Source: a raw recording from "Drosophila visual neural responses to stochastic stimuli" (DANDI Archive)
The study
The authors alter ion channel expression in single cell types of the fly's motion-detection circuit and ask how the timing of excitatory and inhibitory inputs affects the speed tuning of the direction-selective T4 (light edges) and T5 (dark edges) cells.

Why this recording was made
It is one of many. Its label suggests a genetic control: CT1 driver (CT1 is an amacrine cell that inhibits T4) with no manipulation. The optic lobe of a living female fly was imaged by two-photon microscopy (930 nm). T4 and T5 carry GCaMP6f, brighter when calcium rises. Left: fluorescence, fixed contrast. Right: dF/F against each pixel's 25th percentile in this clip, from -34.6% (black) to +480.8% (white), dim pixels damped. The session used visual stimuli, including isolated bars, but what was shown during this clip, and when, is not stored. The clip covers 0 to 59.69 s: raw frames 1-780 of 12762, four averaged per frame (about 0.31 s, taking 13 Hz as correct), so faster changes are blurred. Scale and orientation are not recorded. Stored frames appear motion-corrected; black margins, edge signals and jumps may be artefacts, and horizontal stripes or uniform flicker are probably stray stimulus light.
Question for this recording: does fluorescence in T4 and T5 change during the clip, and if so where and when?

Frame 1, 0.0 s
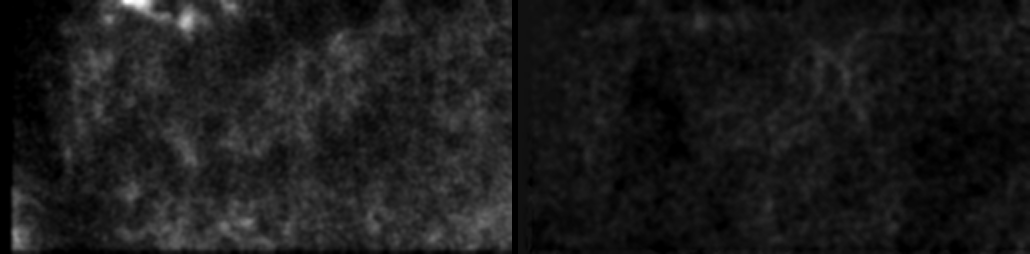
T4 and T5 are the first strongly direction-selective neurons in the fly's motion pathway. From other work, each T4 dendrite in the medulla pools excitatory and inhibitory inputs from neighbouring points in visual space, and CT1 supplies part of the inhibition; T5 does the equivalent job for dark edges in the lobula. The relative timing of those inputs makes a cell respond to one direction and tunes it to certain speeds. T4 and T5 axons then end in four layers of the lobula plate, one per preferred direction. Here CT1 is probably unaltered, so the recording should show the circuit's normal calcium responses, against which altered channel expression can be judged.

At the start, the T4 and T5 processes sit near their resting calcium level. GCaMP6f gives a dim, mottled signal through the neuropil, as expected from many fine, intermingled neurites, and dF/F is close to baseline almost everywhere. The bright patches at one edge of the tissue barely stand out in dF/F, so they more likely reflect dense indicator or persistently high fluorescence than a fresh response. A faint meshwork of slightly raised dF/F could be weak activity or small tissue shifts. No terminal is clearly responding yet, and which lobula plate layers are in view cannot be told.

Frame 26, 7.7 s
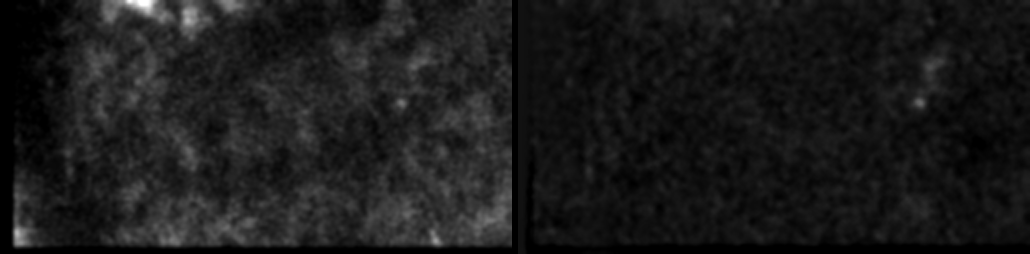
A small group of T4/T5 neurites has raised its fluorescence while most of the neuropil stays near rest. From about 0.6 s a short chain of spots lights up in dF/F on the side of the tissue away from the bright edge patches. It holds a fairly steady level, around 80% above baseline, to about 7 s, and at 7.7 s the lower spot remains distinct while the rest of the chain has weakened. GCaMP6f usually decays within about a second, so a signal lasting several seconds suggests continued or repeated calcium entry. So flat a plateau would also fit a slight focus shift that holds these neurites in the plane. The beaded form would suit swellings on one axon or a few neighbouring terminals, which probably share a small patch of visual space. A visual response and spontaneous activity both remain possible.

A corner of the tissue also brightens at 1.2 s and then dims, but edge movement could explain that. The strong field-wide dF/F pattern at 3.4–4.3 s coincides with a jump of the whole image, so it is not a calcium response.

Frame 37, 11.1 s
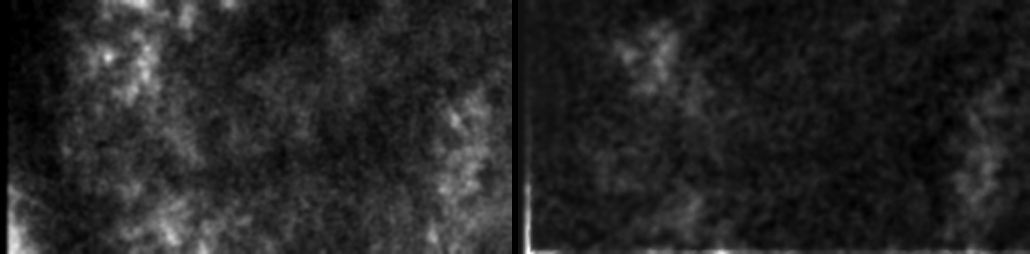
Groups of T4/T5 neurites now raise their calcium together, in separate patches and in sequence. The earlier chain fades by 8.9 s. A new patch then starts on that same side of the tissue, is clear at 9.2 s and is strongest around 9.8 s, when it extends into a mottled band; at 11.1 s it is dimmer but still raised. Across the neuropil, a compact group at the margin below the bright edge patches lights up at 10.5–10.8 s. A second group, beside those patches, is strong by 10.8 s, and by 11.1 s the margin group has faded while a fainter one appears by the lower border. The image shifts slightly at 9.5–10.2 s and adds streaks to dF/F, but the central neuropil gains far less than these groups, so movement does not explain them.

The mottled texture suggests many neighbouring terminals or dendrites active together. Because T4/T5 projections are retinotopic, an edge or bar crossing visual space could recruit groups in turn. Three of four other control flies also begin responding between 8 and 9.5 s of their clips, which favours a shared visual stimulus over spontaneous firing, although its form is not stored. The bright lines along the image margins are probably registration artefacts.

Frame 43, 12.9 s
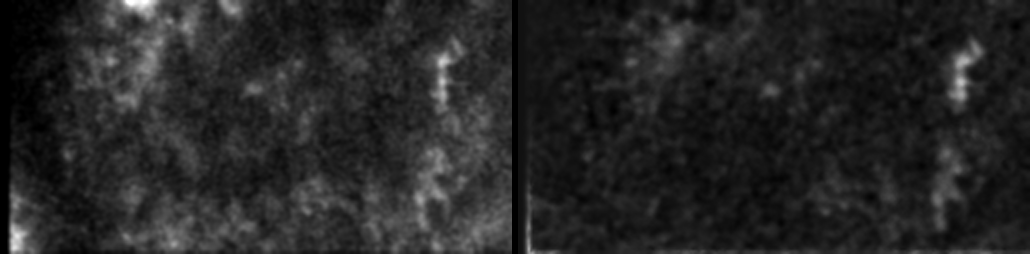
T4/T5 neurites now become active as a travelling sequence, each group raising its calcium briefly just as its neighbour fades. Activity is at the lower border by 11.4 s, nearer the end with the bright edge patches. It then steps along that border at 11.7, 12.0 and 12.3 s, reaches a branched chain on the side away from the patches at 12.6 s, and by 12.9 s includes a sharper beaded chain further up that side. With the margin group at 10.8 s, the run crosses most of the tissue in about two seconds. Most groups peak for only a frame or two, so this looks like brief calcium entry passing between cells, unlike the long-lasting first chain.

Neighbouring terminals represent neighbouring points in space, so an edge or bar sweeping across the eye is the likeliest cause. Other control flies show a sweep at nearly the same clip time, which spontaneous firing would not produce; the exact stimulus remains unstored.

Meanwhile the earlier mottled band fades by about 12.3 s, and the group near the bright patches weakens more slowly. A central patch rises briefly at 11.7 s, while a small spot beside it persists, dimming, from 11.4 s.

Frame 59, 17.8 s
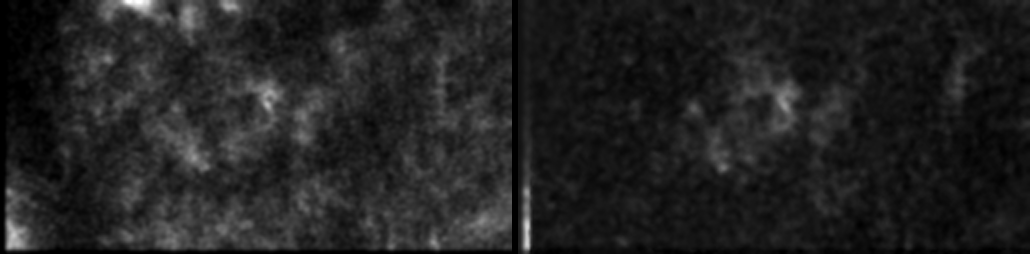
T4/T5 neurites in the central neuropil, mostly quiet until now, raise their calcium twice, and other groups are reused. The sharp beaded chain is almost gone by 13.8 s, less than a second after its peak, then flashes again at 17.5 s and is fading by 17.8 s. On that same side, a curved group lights up at 14.2 s and persists to 16.3 s. A broad central network rises at 15.4 s, is near rest at 16.3 and 16.9 s, then returns from 17.2 s and is stronger at 17.8 s, sharing its lower branch with the first rise. A compact border patch also reappears at 16.0–16.3 s.

This return to the same places suggests that the same terminals are driven again, probably by repeated visual input, although recurrent spontaneous activity is possible. The order now looks less like a single sweep than at 11.4–12.9 s: distant groups overlap, with a near-quiet gap at 16.9 s. Near the bright patches, a compact spot brightens from 14.2 s, peaks at 14.8 s at about three times its baseline and falls by 15.4 s. It is therefore a separate local response, leaving only weak activity there until 16.9 s.

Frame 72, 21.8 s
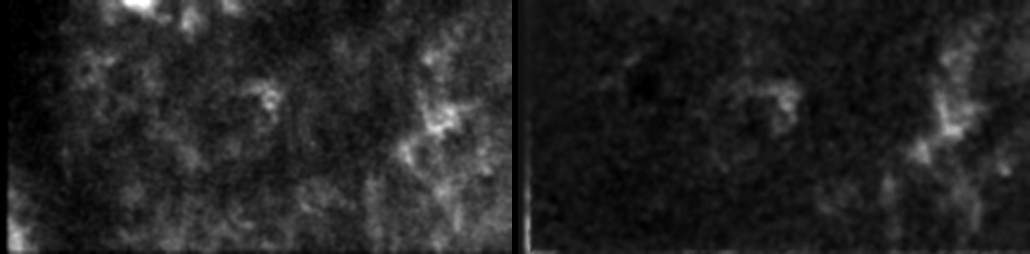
A large group of T4/T5 neurites on the side away from the bright patches raises its calcium abruptly, starting at 21.5 s and strong by 21.8 s. The signal fills a branched, patchy path much wider than the beaded chain next to it, so several neighbouring neurites are probably recruited together. That chain had brightened at 20.6–20.9 s and dimmed by 21.2 s, so activity may be passing to adjacent terminals, as a moving stimulus could cause, but a separate second drive is equally possible.

In contrast, the broad central network shrinks to a compact, hooked core. This core is strongest from 18.5 to 20.0 s, dims by 21.2 s and is still raised at 21.8 s. Four seconds outlasts a single GCaMP6f transient, so its calcium entry is probably sustained or repeated. The network's lower branch is clear again at 19.1 s, then fades, showing that neighbouring neurites follow different time courses. A group near the lower border rises weakly several times and most clearly at 20.3 s, and neurites near the bright patches brighten faintly at 19.4–20.3 s.

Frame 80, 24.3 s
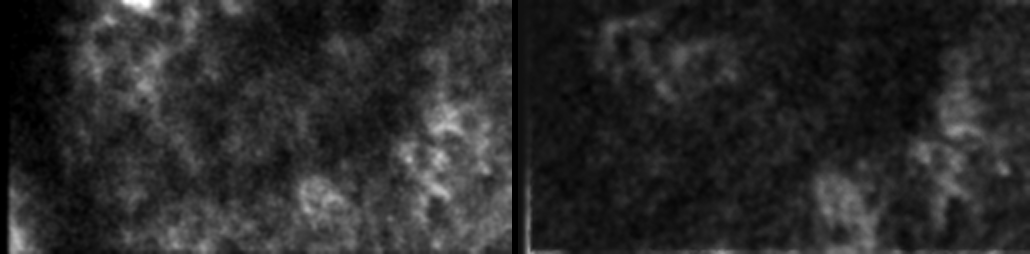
T4/T5 activity now spreads over three separate groups rather than one, and a second sweep sets off along the lower border. A weak spot below the bright patches appears at 23.1 s. Activity is then at the border beside it at 23.4 s, further along at 23.7 s, in a slanting strand at 24.0 s and in a broader, stronger patch at 24.3 s. The direction is that of the 11.4–12.9 s run, toward the side away from the bright patches. The same retinotopic strip is therefore probably driven again by a similar moving edge, and other control flies show a sweep near this clip time too.

The large branched group stays raised throughout but changes shape: its upper limb weakens, and from about 23.4 s more of the signal lies in patchy lower branches. This turnover suggests that some terminals are newly driven as others decay. A weak band joins it to the lower border at 22.2–22.8 s. The central hooked core rebounds at 22.5 s, then is close to rest by 23.1 s.

Near the bright patches, another network builds from 23.1 s and is clear at 24.3 s. Co-activity at such distant sites fits poorly with one narrow bar driving a single layer. Several moving features, layers with different preferred directions, or some spontaneous activity could each contribute.

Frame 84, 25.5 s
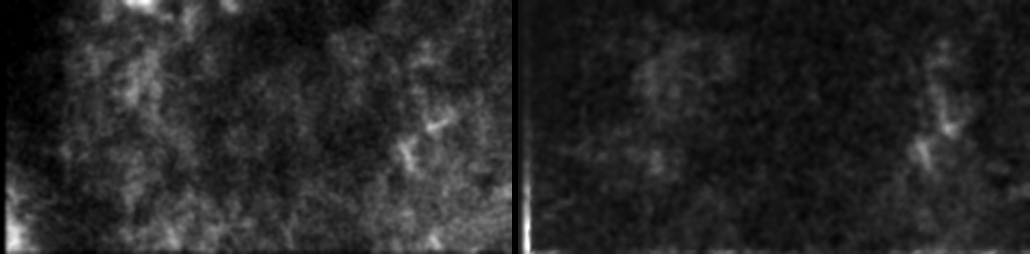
T4/T5 activity near the lower border now moves from one group of neurites to the next. The patch seen at 24.3 s falls close to rest by 24.6 s, while adjacent neurites, on the side toward the large branched group, rise in its place. By 24.9 s the active zone lies right beside that group, and by 25.2 s it is diffuse and fading. Such quick replacement suggests brief calcium entry handed across neighbouring terminals, as a moving edge could produce, although the stimulus is unknown.

The large branched group meanwhile loses its patchy lower branches and narrows to two compact, bright segments. These stay raised throughout and are sharpest at 25.5 s, when a thin upper limb has also returned. They probably belong to a few terminals that are still driven while neighbours decay.

Near the bright patches, the network fades more gradually, its outer loop first. A small spot below it appears by 24.9 s and persists, so that region is not uniformly shutting down.

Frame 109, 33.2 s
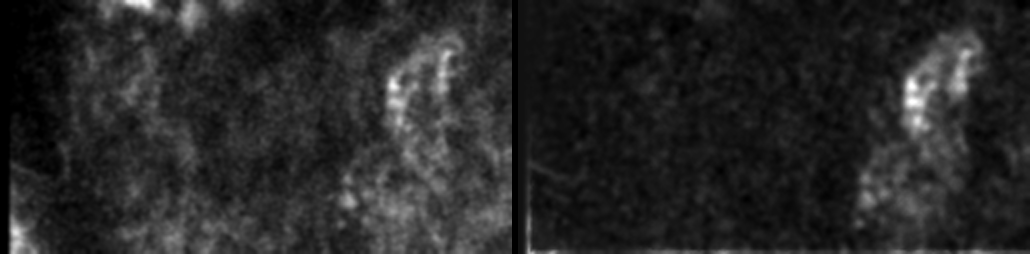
T4/T5 neurites on the side away from the bright patches go from weak, lingering activity to one of the strongest responses so far, starting at 32.9 s and peaking at 33.2 s. Two beaded columns brighten together, with a dimmer, mottled network extending toward the lower border. One column lies on the chain that was raised from 0.6 to 7.7 s, the other on the sharp chain that flashed at 12.9 s, so known terminals are being re-driven. Their joint rise probably reflects a shared strong input, such as an edge moving in the preferred direction. Other control flies also become strongly active around 33 s of their clips, so a spontaneous burst is unlikely.

Before this, the two compact segments lose strength, while the first chain stays dimly raised, near 75% above baseline, from about 26 to 32.6 s. That may be low, sustained calcium entry, although a slight focus shift could also hold it above baseline; it repeats the steady level seen at the start. A looped branch nearby is clear at 26.8–28.0 s, fades, then returns weakly at 32.0 s, suggesting a second drive.

Near the bright patches, the network declines gradually and is at rest by 33.2 s, so the new response is local.

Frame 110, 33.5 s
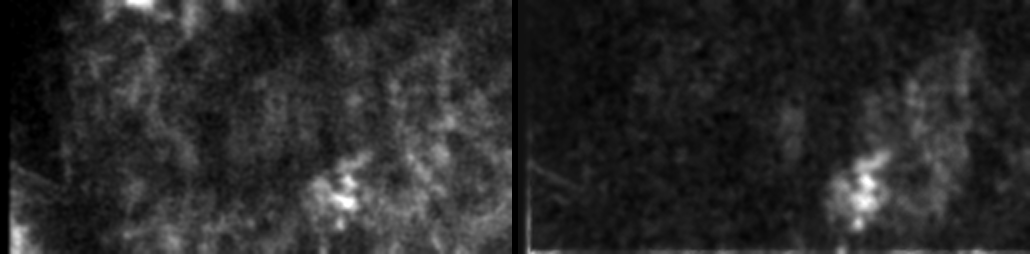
Strong calcium entry passes within one frame from the two beaded columns to a neighbouring cluster of T4/T5 neurites nearer the lower border. The columns, among the strongest signals at 33.2 s, leave only a faint, diffuse trace at 33.5 s. The cluster, with a short oblique branch above it, goes from a few dim spots to several bright ones. Those spots were already slightly raised, so these neurites were probably just beginning to respond as the columns peaked. The tissue keeps its position between the two frames, which argues against whole-image movement.

So steep a fall suggests that the columns' drive was brief and had ended, with GCaMP6f signal decaying. Retinotopic neighbours driven in turn by a moving edge would explain the handover; a spontaneous burst spreading locally could look similar. The order reverses that of 11.4–12.9 and 23.4–24.9 s, when activity moved along the lower border toward this side, and the cluster lies deeper in the tissue than those runs. An opposite motion direction, read by cells with the opposite preference, could explain both differences. A weak central patch also appears, too faint to interpret yet.

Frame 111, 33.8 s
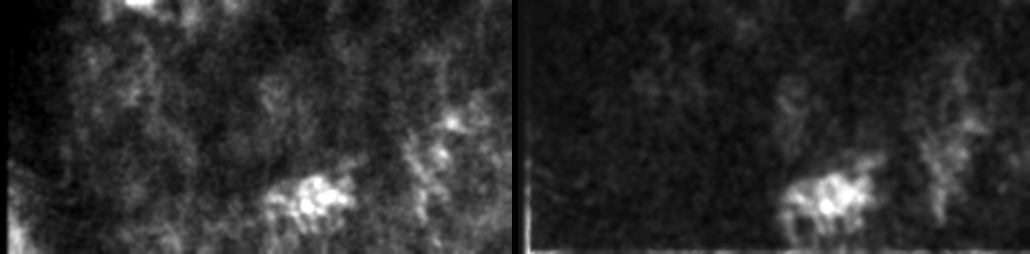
The active T4/T5 population keeps moving away from the beaded columns, along the lower border. Within 0.3 s the compact cluster becomes a broad patch, as neurites on its far side, only dimly raised at 33.5 s, reach strong dF/F. The first bright spots remain within the patch, while the oblique branch nearest the columns dims and so does the lowest spot. Both stay in place, so calcium is rising in further neurites rather than tissue shifting. Thin processes below the patch also light up, possibly neurites belonging to the same cells.

This third step in one direction strengthens the idea of retinotopic neighbours driven in turn by a moving edge, although the stimulus remains unknown and a spreading spontaneous burst is possible. The overlap probably combines new calcium entry with slower GCaMP6f decay.

Near the columns, the diffuse trace resolves into a branched strand with a few brighter beads, so activity there has not wholly ended. The weak central patch persists.

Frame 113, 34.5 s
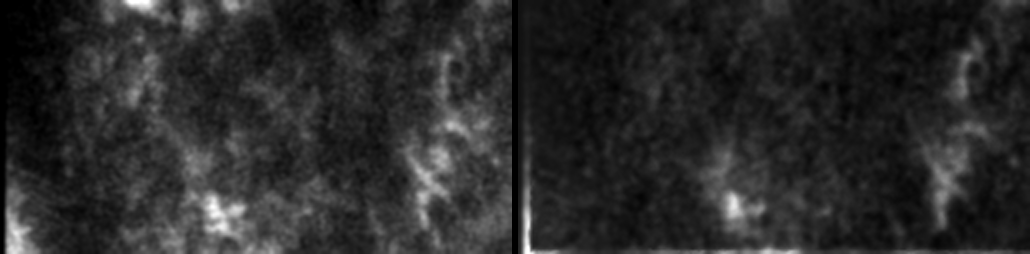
T4/T5 activity takes a further step along the lower border, away from the beaded columns, and weakens as it goes. By 34.2 s the broad patch has dimmed, first on the side nearest the columns, leaving its far-side neurites the most active. By 34.5 s it is close to rest, and a smaller cluster beyond it has risen, with a hazy extension above. This continued one-way order fits a moving edge driving retinotopic neighbours in turn better than a burst spreading outward, though the stimulus is unknown. The weaker response may mean fewer cells recruited, or calcium entry only partly captured in this frame.

The central patch peaks at 34.2 s and is nearly gone at 34.5 s, so it was a brief response separate from the border sequence. Meanwhile the branched strand by the columns stays raised and a curved upper limb brightens at 34.5 s. Its persistence suggests sustained or repeated drive, and argues that the border patch's loss is not a whole-field focus shift.

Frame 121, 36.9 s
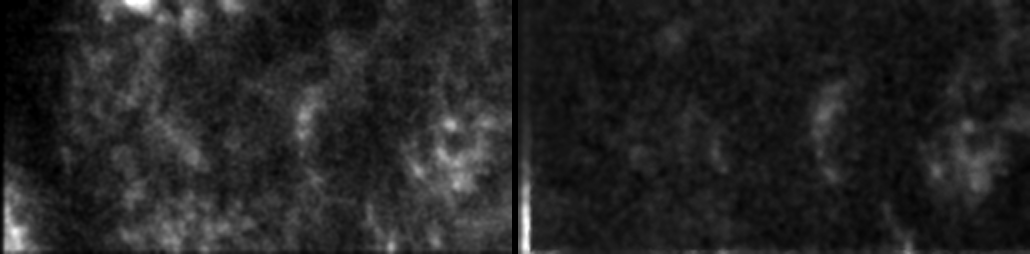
The T4/T5 sequence along the lower border now completes its run toward the bright edge patches and ends, and activity shifts to the central neuropil. At 34.8 s the last border cluster is still active, while the haze above it sharpens into a curved strand reaching toward those patches. At 35.1 s neurites beside the patches respond clearly, and more of the field is active than at any earlier moment. By 35.4 s this response has weakened and the cluster has largely faded. The sequence thus turns inward about two seconds after it started, as a moving edge might produce on a curved retinotopic map.

Centrally, a small spot is followed by a second above it by 35.7 s. They join into a curved strand that is strongest at 36.9 s. This rise over more than a second suggests calcium entry building up or recruiting further neurites.

Away from the bright patches, the upper limb, which lies on the beaded chain of 12.9 s, peaks at 34.8 s, fades by 36.0 s and returns briefly at 36.6 s. The branched strand below weakens, then gives way from 36.3 s to a broader, clustered patch, probably neighbouring terminals newly driven rather than the same ones persisting.

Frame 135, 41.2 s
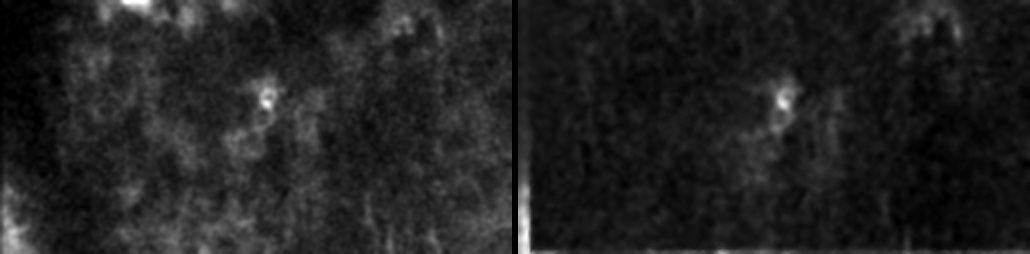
T4/T5 activity in the central neuropil is re-driven and then passes to neighbouring neurites. The curved strand weakens partly by 39.1 s, then brightens again from 39.4 s as a more branched patch in nearly the same place, strongest at 40.3 s, so its terminals or close neighbours probably receive a second input. An adjacent process joins from 40.0 s, and by 40.6 s it shows a knot, a small loop and a thin side branch. By 41.2 s the knot is the strongest signal present, while the first patch and the side branch have dimmed. The knot lies where the hooked core stayed active from 17.8 to 21.8 s, so the same terminals are probably driven again.

A moving edge could produce this handover, but one step cannot exclude spontaneous firing. Between the strand and the bright patches, a further group rises at 38.8–39.4 s, then fades; it overlaps the lower branch seen at 19.1 s.

Away from the bright patches, the clustered group fades by 38.5 s, returns briefly as a compact spot at 38.8 s and is near rest by 41.2 s. A separate group near the upper border there starts faintly at 40.6 s and is clear at 41.2 s, so recruitment occurs at several sites.

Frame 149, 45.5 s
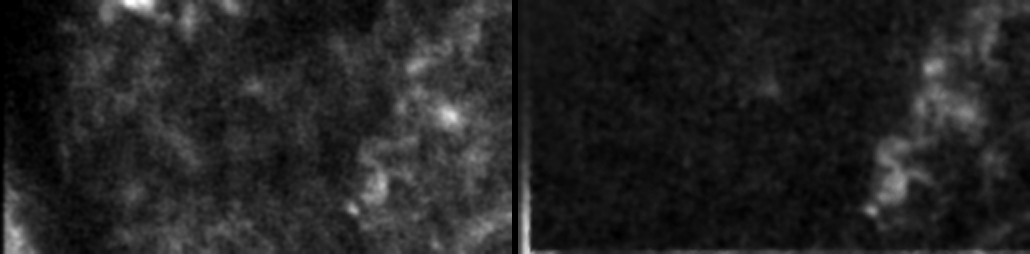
T4/T5 neurites on the side away from the bright patches go from near rest to a strong response that itself travels. At 45.2 s calcium is high only in clusters near the upper border. By 45.5 s it fills a long, winding series reaching toward the lower border. Neighbouring terminals are thus probably recruited in turn, as a moving edge on the retinotopic map could do, though an elongated bar could also drive several at once. A slight tissue or focus shift, suggested by a corner process brightening, is already present at 44.9 s while these clusters are dark, so it is unlikely to explain the rise.

Before this, activity is local and winds down. The central knot declines slowly and is only a trace by 44.9 s, outlasting a single GCaMP6f transient, so calcium entry probably continued. The upper-border group spreads inward by 42.2 s, when the beaded chain flashes strongly; the chain returns at 44.3 s. A small branched process beyond it is clear at 42.2–43.1 s, and a lower-border group rises weakly at 43.1 s. Neurites near the bright patches respond at 41.8 s and more strongly at 44.3 s, suggesting two separate drives.

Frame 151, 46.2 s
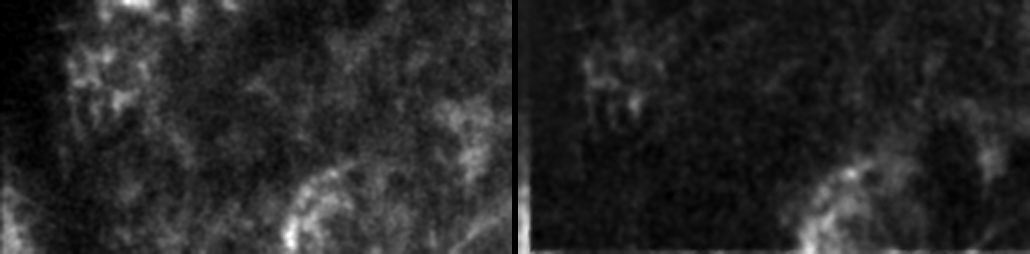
The active T4/T5 population moves off the winding clusters toward the lower border as a front, with fresh calcium entry ahead and decaying signal behind. The clusters nearest the upper border fade first, by 45.8 s, while the lower ones hold and faint haze appears in the neurites beyond them. By 46.2 s those neurites form a bright, beaded arc reaching the border, and the old clusters are only a diffuse trace. The route resembles the start of the 33.2–34.5 s sequence, so the same retinotopic neighbours may be driven in the same order by a similar moving edge; the stimulus remains unknown.

Two other sites join in. A patch on the outer side of the upper clusters strengthens as they fade, and near the bright patches a spot and thin process at 45.8 s become a branched network at 46.2 s. Such separate, simultaneous recruitment suggests several moving features or layers with different preferred directions, although spontaneous activity could contribute. A weak central spot fades.

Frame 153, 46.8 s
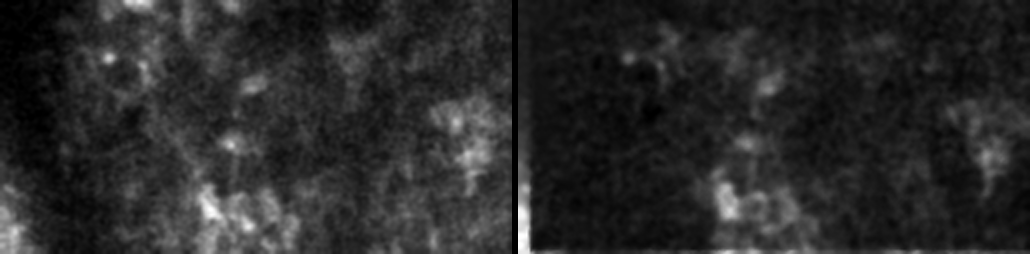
T4/T5 calcium entry keeps advancing along the lower border, away from the winding clusters, with each group giving way to the next in about 0.3 s. The beaded arc gives way by 46.5 s to a very bright, branched cluster beyond it. By 46.8 s the leading signal is a compact knot further on, with dimmer, ring-like neurites trailing behind, probably GCaMP6f decaying in terminals whose drive has passed. This repeats the direction and stepwise order of 33.2–34.5 s, strengthening the case for retinotopic neighbours driven by a similar moving edge, although the stimulus is unknown.

In the central neuropil, a slanting strand rises at 46.5 s and shrinks to a spot at its lower end by 46.8 s. A second spot then appears, with a thin process reaching toward the border group; whether they belong to one cell cannot be told.

Near the bright patches, the branched network largely fades, leaving a spot and thin process. The outer patch on the opposite side stays raised in place, so a whole-image shift cannot explain the sequence.

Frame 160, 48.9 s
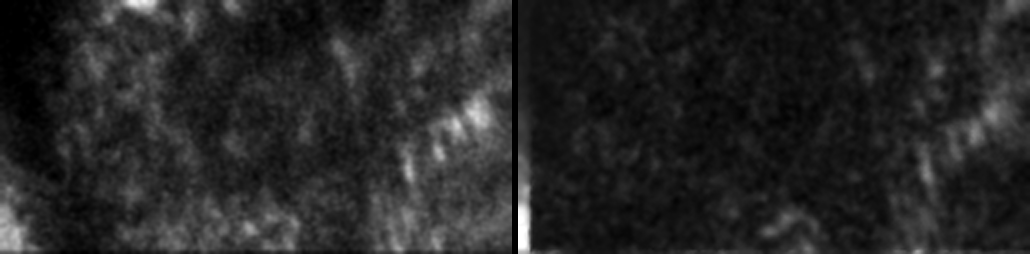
The T4/T5 sequence completes its run along the lower border, turns up the tissue margin toward the bright patches, and ends. By 47.1 s the compact knot gives way to diffuse patches further on. By 47.4 s calcium is highest in a sharp, branched process at the margin, joined by a curved strand reaching the neurites near the bright patches. By 48.0 s all of these are close to rest. Both the inward turn and the crossing time, a little over two seconds from the start at 45.2 s, resemble the 33–35 s sequence. The same retinotopic route is therefore probably being driven again by a similar moving edge, though the stimulus remains unknown.

On the opposite side, the outer patch shrinks to a small ring by 48.0 s. From 48.3 s an oblique row of short, parallel segments brightens beside it, and by 48.9 s the row is strongest. Tissue texture there is stretched in the same frames, so movement within the averaged frames probably shapes the segments, and a focus shift could add to their brightness. Regularly spaced columns driven together are a weaker explanation. A small arc at the lower border rises from 48.6 s and is clear at 48.9 s.

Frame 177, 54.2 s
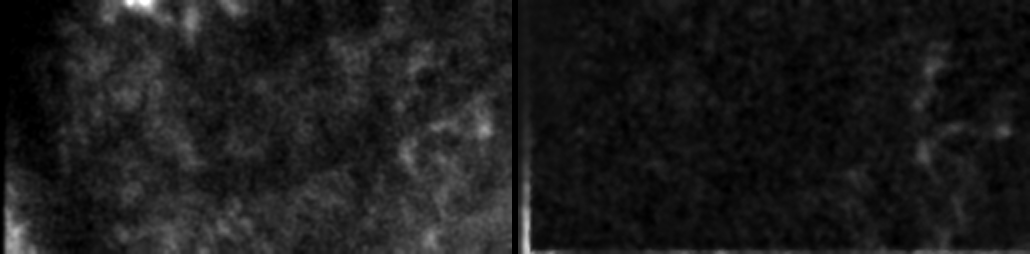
T4 and T5 enter a quiet phase after the sequence ends: no group hands activity to the next, and most of the neuropil stays near rest. The small lower-border arc dims by 49.8 s, brightens again at 50.2 s and fades by 51.4 s, so those neurites probably received two brief inputs. This lull would fit a gap between stimuli or motion that drives few of these cells, but the stimulus is unknown.

On the side away from the bright patches, the oblique row resolves into a curved process with a spot at each end, plus a beaded chain above and a thin, winding neurite below. These hold nearly the same shape for about five seconds and dim only slowly. The chain is the one that was dimly raised at 1–7 s and again at 26–32 s, so the same neurites stand out in each quiet spell. Tonic calcium is possible, but a focus shift bringing brighter neurites into the plane explains such steadiness at least as well. The parallel segments at 48.9 s now look more like spots smeared by movement than regularly spaced columns.

